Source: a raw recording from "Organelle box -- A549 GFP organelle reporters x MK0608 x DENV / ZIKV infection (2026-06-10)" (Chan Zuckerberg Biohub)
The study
Live A549 human lung adenocarcinoma cells carrying one GFP organelle marker and one mCherry virus reporter are imaged in 3D on a spinning-disk confocal. Wells are uninfected or infected with the virus matching the reporter, and receive MK-0608 (an inhibitor of viral genome replication) or its solvent DMSO.

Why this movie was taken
It is one of 16 fields listed for the condition Zika virus plus 30 uM MK-0608 (well D5), to be compared with infected DMSO and uninfected wells. Fields of a well may overlap and are not independent replicates. Top left: GFP-TOMM20 (mitochondrial outer membrane), maximum projection that may not span the whole cell depth. Top right: label-free phase, one plane. Bottom left: mCherry pAL17, a ZIKV translocation sensor; from general knowledge, such sensors are anchored in the endoplasmic reticulum and enter the nucleus once cut by viral protease. Bottom right: merge, GFP green, mCherry magenta. Four frames, 6 h apart (0 to 18 h after the first); filming began a few hours after virus was added, dose not given. 0.352 µm per pixel. Gamma 0.7, fixed contrast; bright parts can saturate. No bleaching, drift or focus correction. Cells can move, divide or detach unseen between frames.

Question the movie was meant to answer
In virus-exposed, drug-treated cells, where is the sensor signal over time, and do the mitochondria or cells change?

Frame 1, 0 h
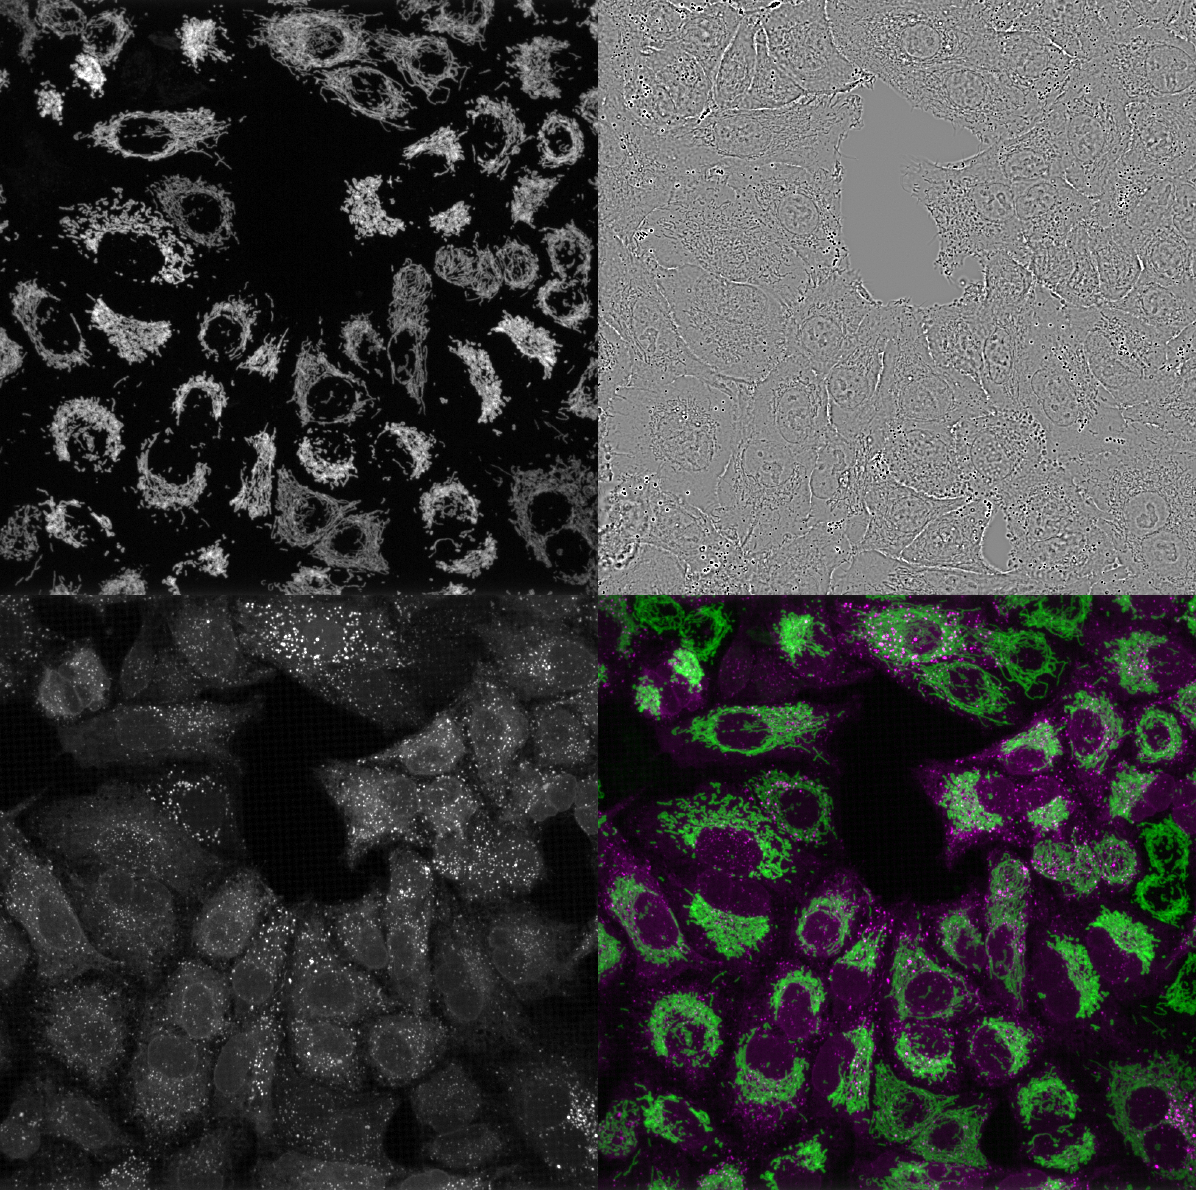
These A549 lung epithelial cells carry two reporters: GFP-TOMM20 marks the mitochondrial outer membrane, and pAL17 senses Zika protease. Incoming Zika RNA is normally translated at the ER, and the NS2B-NS3 protease cuts the viral polyprotein there. Sensors of this kind sit in the same membrane, so cutting should release mCherry to the nucleus; in a comparable dengue reporter this began about 8 h after infection and never occurred in mock cells (PMC9640912). MK-0608, a nucleoside analogue, blocks genome copying rather than entry or first translation, so a little protease could still form, but its amplification should fail. The test is whether nuclear sensor builds up and whether the mitochondria respond.

At this first time point the cells form a nearly confluent, well-spread sheet with one large gap of about 2,100 µm² and a second, much smaller one. One cell at a lower corner has a coarse, raised surface, but there is no widespread rounding. The sensor spreads dimly through the cytoplasm, with bright puncta that vary greatly between cells; these are probably lysosomes or aggregates holding mCherry, whose fluorescence persists in lysosomes (PMC3931630). Some nuclei are faintly visible, a few as bright as their cytoplasm or slightly brighter, but none stands out strongly, so there is no clear sign of cleavage. Mitochondria range from long tubules around the nucleus to dense, shorter elements capping one side. Uninfected fields at this time show similar puncta, dim nuclei and mitochondrial variety, so these features need no virus or drug, and infection of individual cells is unproven.

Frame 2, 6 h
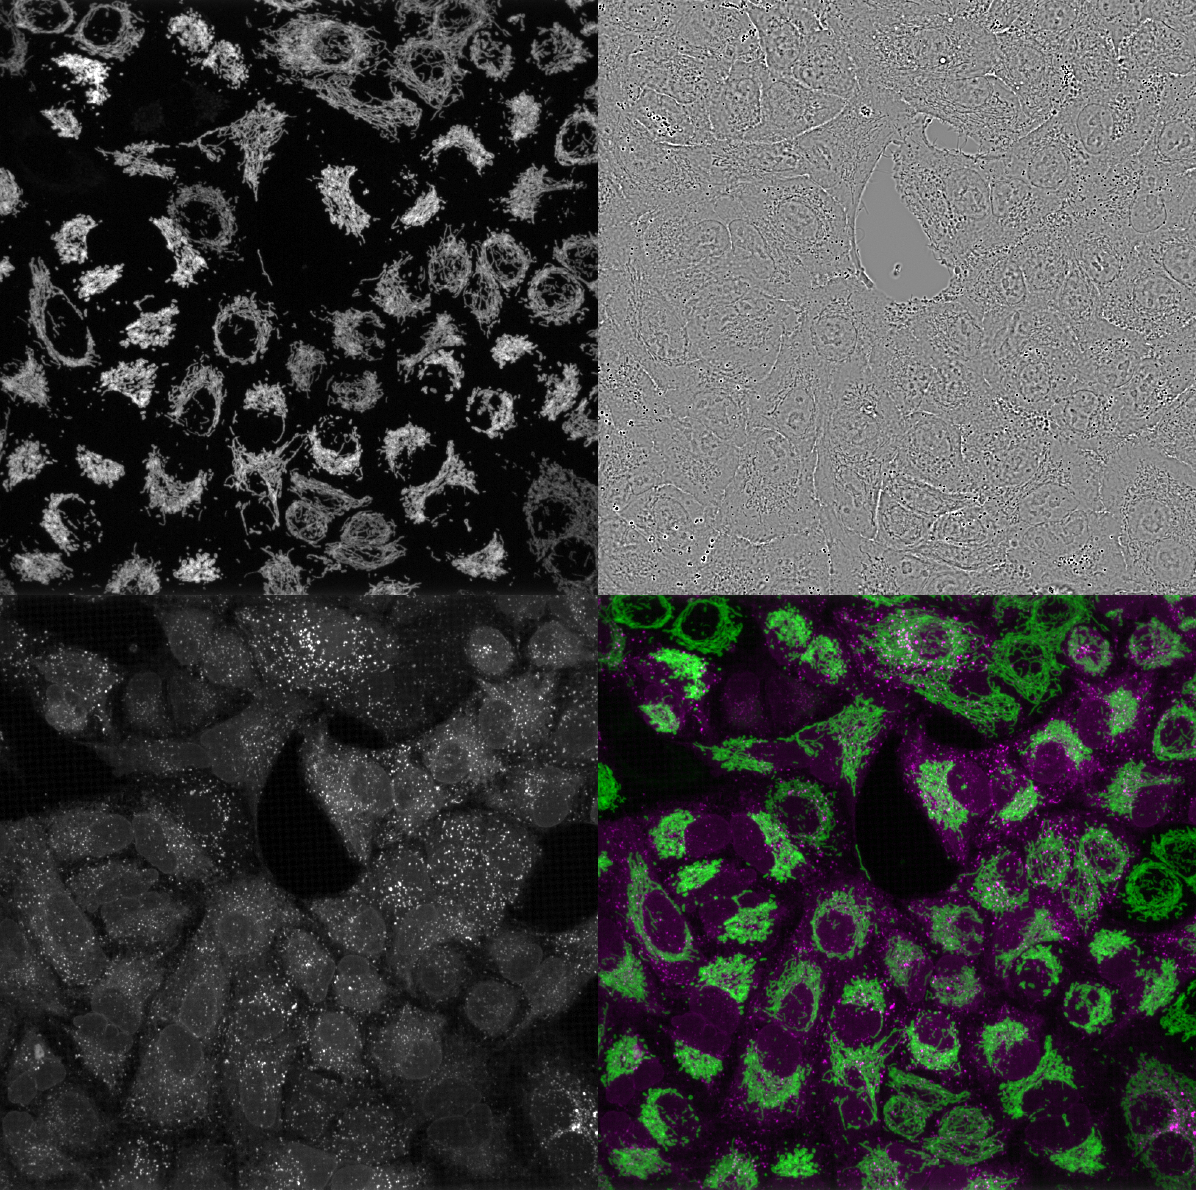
The sheet keeps moving and closing its gaps, so these A549 cells remain motile and adherent. Cells on the left have spread into the main opening, cutting it to well under half its area and leaving a narrower crescent and a small separate pocket; the second small gap has closed. One long mitochondrion lies along the crescent's edge, probably carried into a thin, stretched cell margin. At upper left, the place of one elongated cell with a single nucleus is now held by two adjoining nuclei with separate TOMM20 networks, a thin strand of mitochondria reaching from one toward the other. That is what a recent division would leave, although mitosis itself fell between frames. Farther down, several compact TOMM20 clusters occupy the area of one large cell with scattered mitochondria; division or migration could explain this too.

The sensor still fills the cytoplasm, with cell-to-cell differences in puncta. Some nuclei are outlined more clearly, and a few rounded ones match or slightly exceed their surroundings, but there is no strong nuclear shift. In two infected DMSO fields at this time a handful of nuclei are already clearly bright, while uninfected fields have essentially none. The quiet nuclei here therefore fit MK-0608 holding protease down, but the early difference is small and this is one well per condition. Some cells with clear TOMM20 carry almost no sensor and cannot report cleavage. Mitochondria still range from tubular to compact, without general fragmentation or collapse.

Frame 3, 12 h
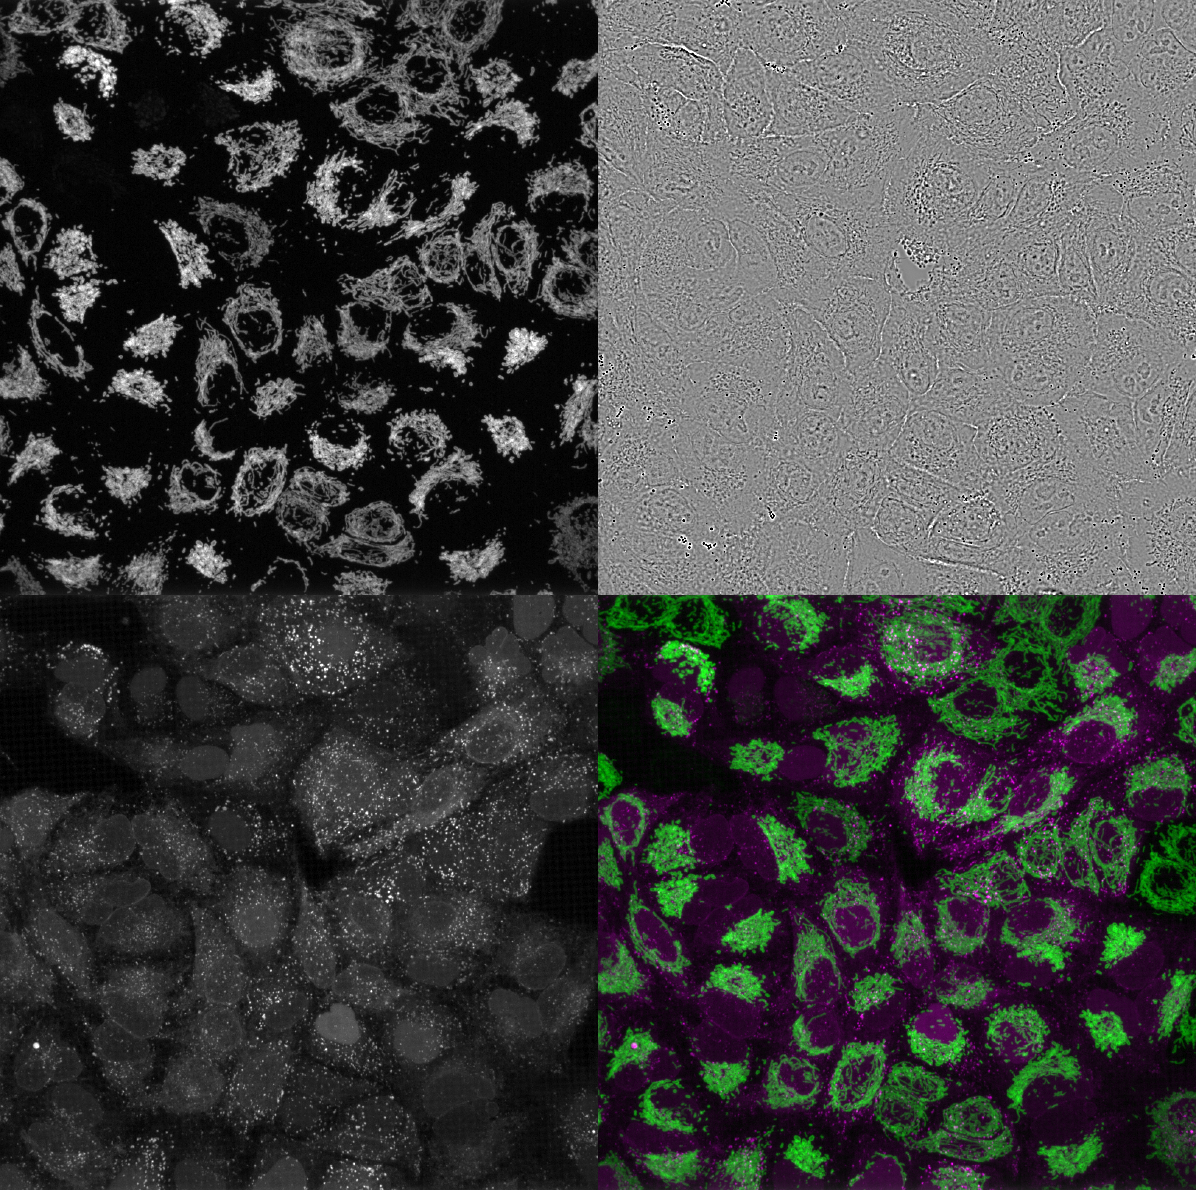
The A549 sheet has almost sealed its main gap: cells have spread in from its borders, leaving a remnant of less than about 100 µm², so migration and adhesion still work in virus plus drug. The long mitochondrion at the old edge is no longer visible.

The sensor is now moving to the nucleus in some cells. One nucleus in the lower centre is about three times brighter than its cytoplasm. The two neighbouring nuclei at upper left, alike at 6 h, have risen together to about twice theirs, and so has a dim pair just above them that carries hardly any TOMM20; several others show smaller excesses. This fits protease cutting and nuclear import, perhaps from early translation of incoming RNA or incomplete drug block. Uninfected fields, with or without drug, show no comparable shift at this time, so background cleavage, reporter leak or projection over thick nuclei is unlikely to explain the stronger cases, though it may add to weak ones. Infected DMSO fields already have many strongly bright nuclei. Here most cells still hold cytoplasmic sensor and puncta, so activation is patchy and weaker, as expected if MK-0608 slows protease build-up.

The cell with the bright nucleus keeps a crescent of mitochondria beside it, much as a cell there did at 6 h. Across the sheet, tubular and compact forms persist without collapse, so nuclear sensor is not visibly coupled to mitochondrial damage.

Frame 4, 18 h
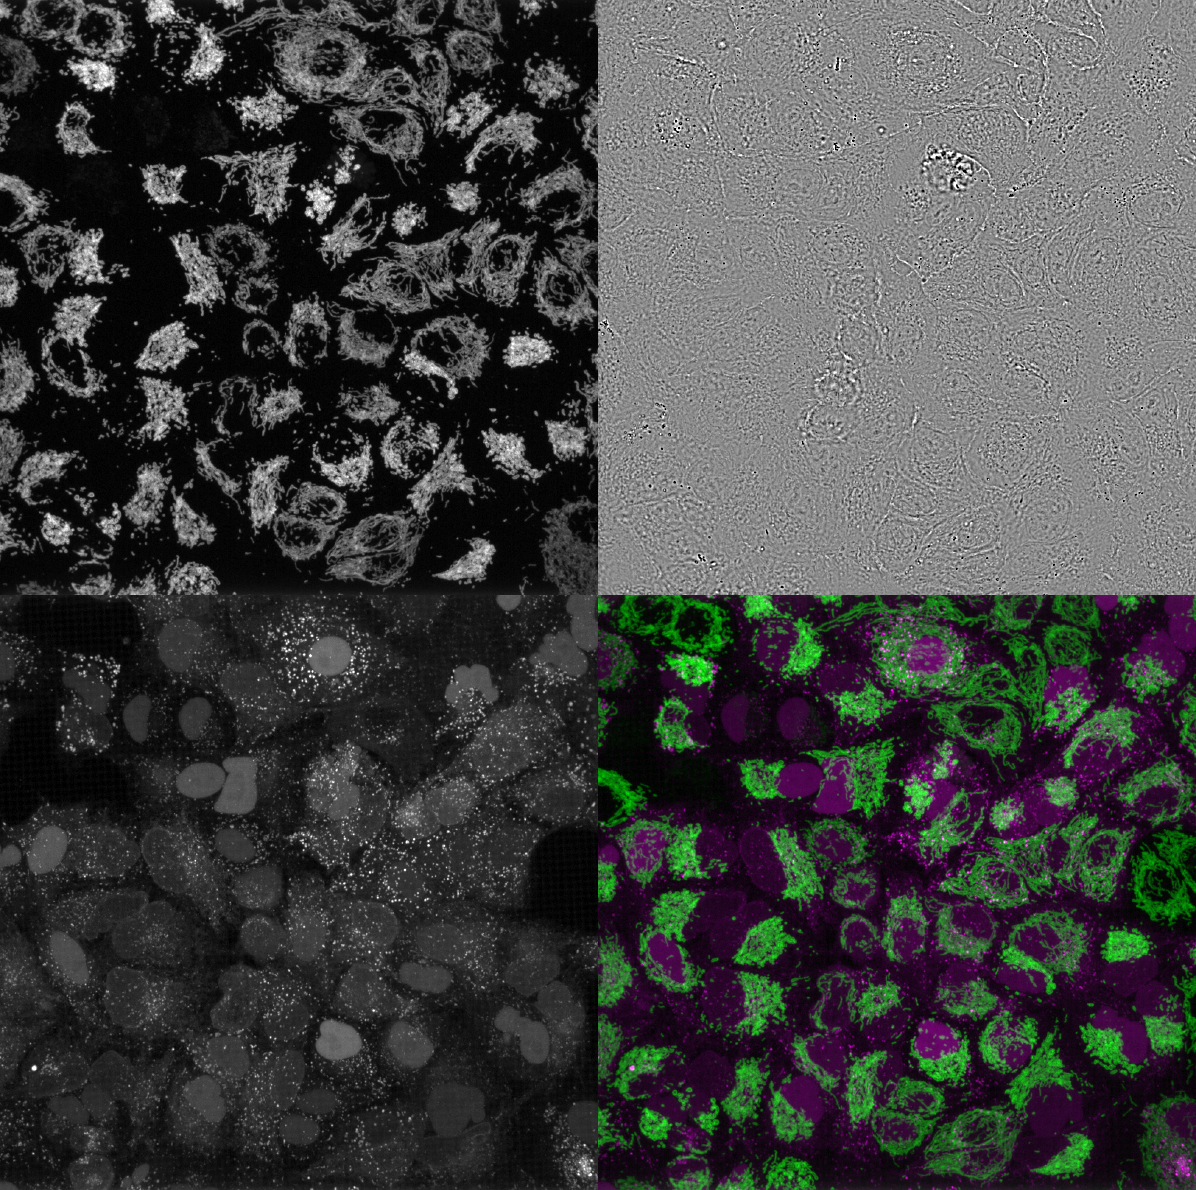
The sensor has now moved toward the nucleus in many cells, at least fifteen in this field. The lower-centre nucleus is brighter still, nearly six times its cytoplasm. The adjacent pair at upper left has climbed together to about three times, and the puncta-rich cell near the top, whose nucleus was only slightly raised before, has also reached about three times. Brightness still varies widely. Continued cleavage and import explain this best: uninfected fields keep almost no bright nuclei over the same 18 h with or without MK-0608, so neither slow background cleavage nor the drug itself produces it. Infected DMSO fields show many more and generally brighter nuclei. This well has reached roughly the level that those passed between 6 and 12 h, and a second field of it looks similar, so protease activity appears delayed and reduced by MK-0608 but not abolished. With one well per condition, the size of the drug effect is uncertain.

Mitochondria mostly stay tubular or compact, and the top cell keeps its long network around a bright nucleus. An exception lies near the former gap, now closed: one cell looks coarsely granular in phase and its TOMM20 forms round clumps beside an indented nucleus bright with sensor, suggesting mitochondrial swelling and cell stress or early death. Several cells near the centre also have rough surfaces but keep thin TOMM20 tubules and dim nuclei; two are small and lie side by side, so recent division is as likely as blebbing. With so few affected, neither virus nor drug can be blamed.

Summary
These A549 cells carry pAL17, a sensor probably tethered to the ER until Zika protease cuts it and frees mCherry to enter the nucleus. MK-0608 blocks genome copying but not entry or first translation, so it should limit protease rather than abolish it. At 0 h the sensor was mainly cytoplasmic, with bright puncta and some faintly visible nuclei. At 6 h some nuclei were better outlined, without a strong shift. By 12 h one lower-centre nucleus was about three times brighter than its cytoplasm, and several others, including an adjacent pair at upper left, had risen less. By 18 h at least fifteen cells had nuclear sensor, at varying levels. Meanwhile the sheet cut its main gap from about 2,100 µm² to well under half by 6 h, nearly sealed it by 12 h and closed it by 18 h, so the cells stayed motile and adherent. TOMM20 showed tubular or compact, nucleus-capping mitochondria throughout. At 18 h one cell near the former gap had clumped mitochondria, coarse granularity and a bright nucleus, and several central cells had rough surfaces.

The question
The sensor is mostly cytoplasmic at 0 and 6 h, strongly nuclear in one cell at 12 h, and nuclear in many cells at 18 h. Mitochondria show no general fragmentation or collapse, and the sheet survives; the stressed-looking cells at 18 h are few. Comparison fields supply much of the cause. Uninfected fields, with or without MK-0608, gain almost no bright nuclei in 18 h, so the strong nuclear signal depends on virus; projection or leak may still add to weak cases. Two infected DMSO fields had a handful of clearly bright nuclei at 6 h, many by 12 h, and about three times as many strongly bright ones as this field at 18 h, while a second field of this well resembled it. MK-0608 therefore probably delays and reduces protease activity without abolishing it. In Vero cells the same compound halved Zika virus yield at about 10 µM (PMC4862633), so incomplete block at 30 µM in another cell type is plausible. With one well per condition and overlapping fields, differences in infection between wells are not excluded. In other human cells Zika fragments mitochondria by 48 h (PMC7381349), later than this movie looks.

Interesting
Nuclear sensor appears at different times, but the two adjacent cells at upper left rise together, to about two times cytoplasm at 12 h and three at 18 h. They stand where one elongated cell with one nucleus stood at 0 h, and at 6 h a strand of mitochondria reached between them, so they are probably sisters sharing inherited virus or sensor. Confidence is high for the staggering, moderate for kinship, low for shared virus as the reason. Imaging every 15 to 30 minutes with lineage tracking, then staining for NS3 or viral RNA, would test this.

Several bright nuclei at 18 h are indented or lobed, some beside compact mitochondria, and lobed bright nuclei are also common in the infected DMSO fields. In A549 cells Zika replication vesicles gather on one side of the nucleus (PMC13288479) and might press on it, but normal juxtanuclear organelles can too, compact mitochondria were present at 0 h, and uninfected nuclei are too faint here for a fair comparison. Confidence in a viral cause is low. 3D nuclear shape with double-stranded RNA staining, compared across wells, would test it.

The puncta-rich top cell gains a bright nucleus by 18 h while keeping puncta and a long mitochondrial network, and uninfected cells have similar puncta. Puncta may be a lysosomal mCherry pool separate from cleavable sensor. Confidence is moderate. LAMP1 labelling and a cleavage-resistant sensor would test it.

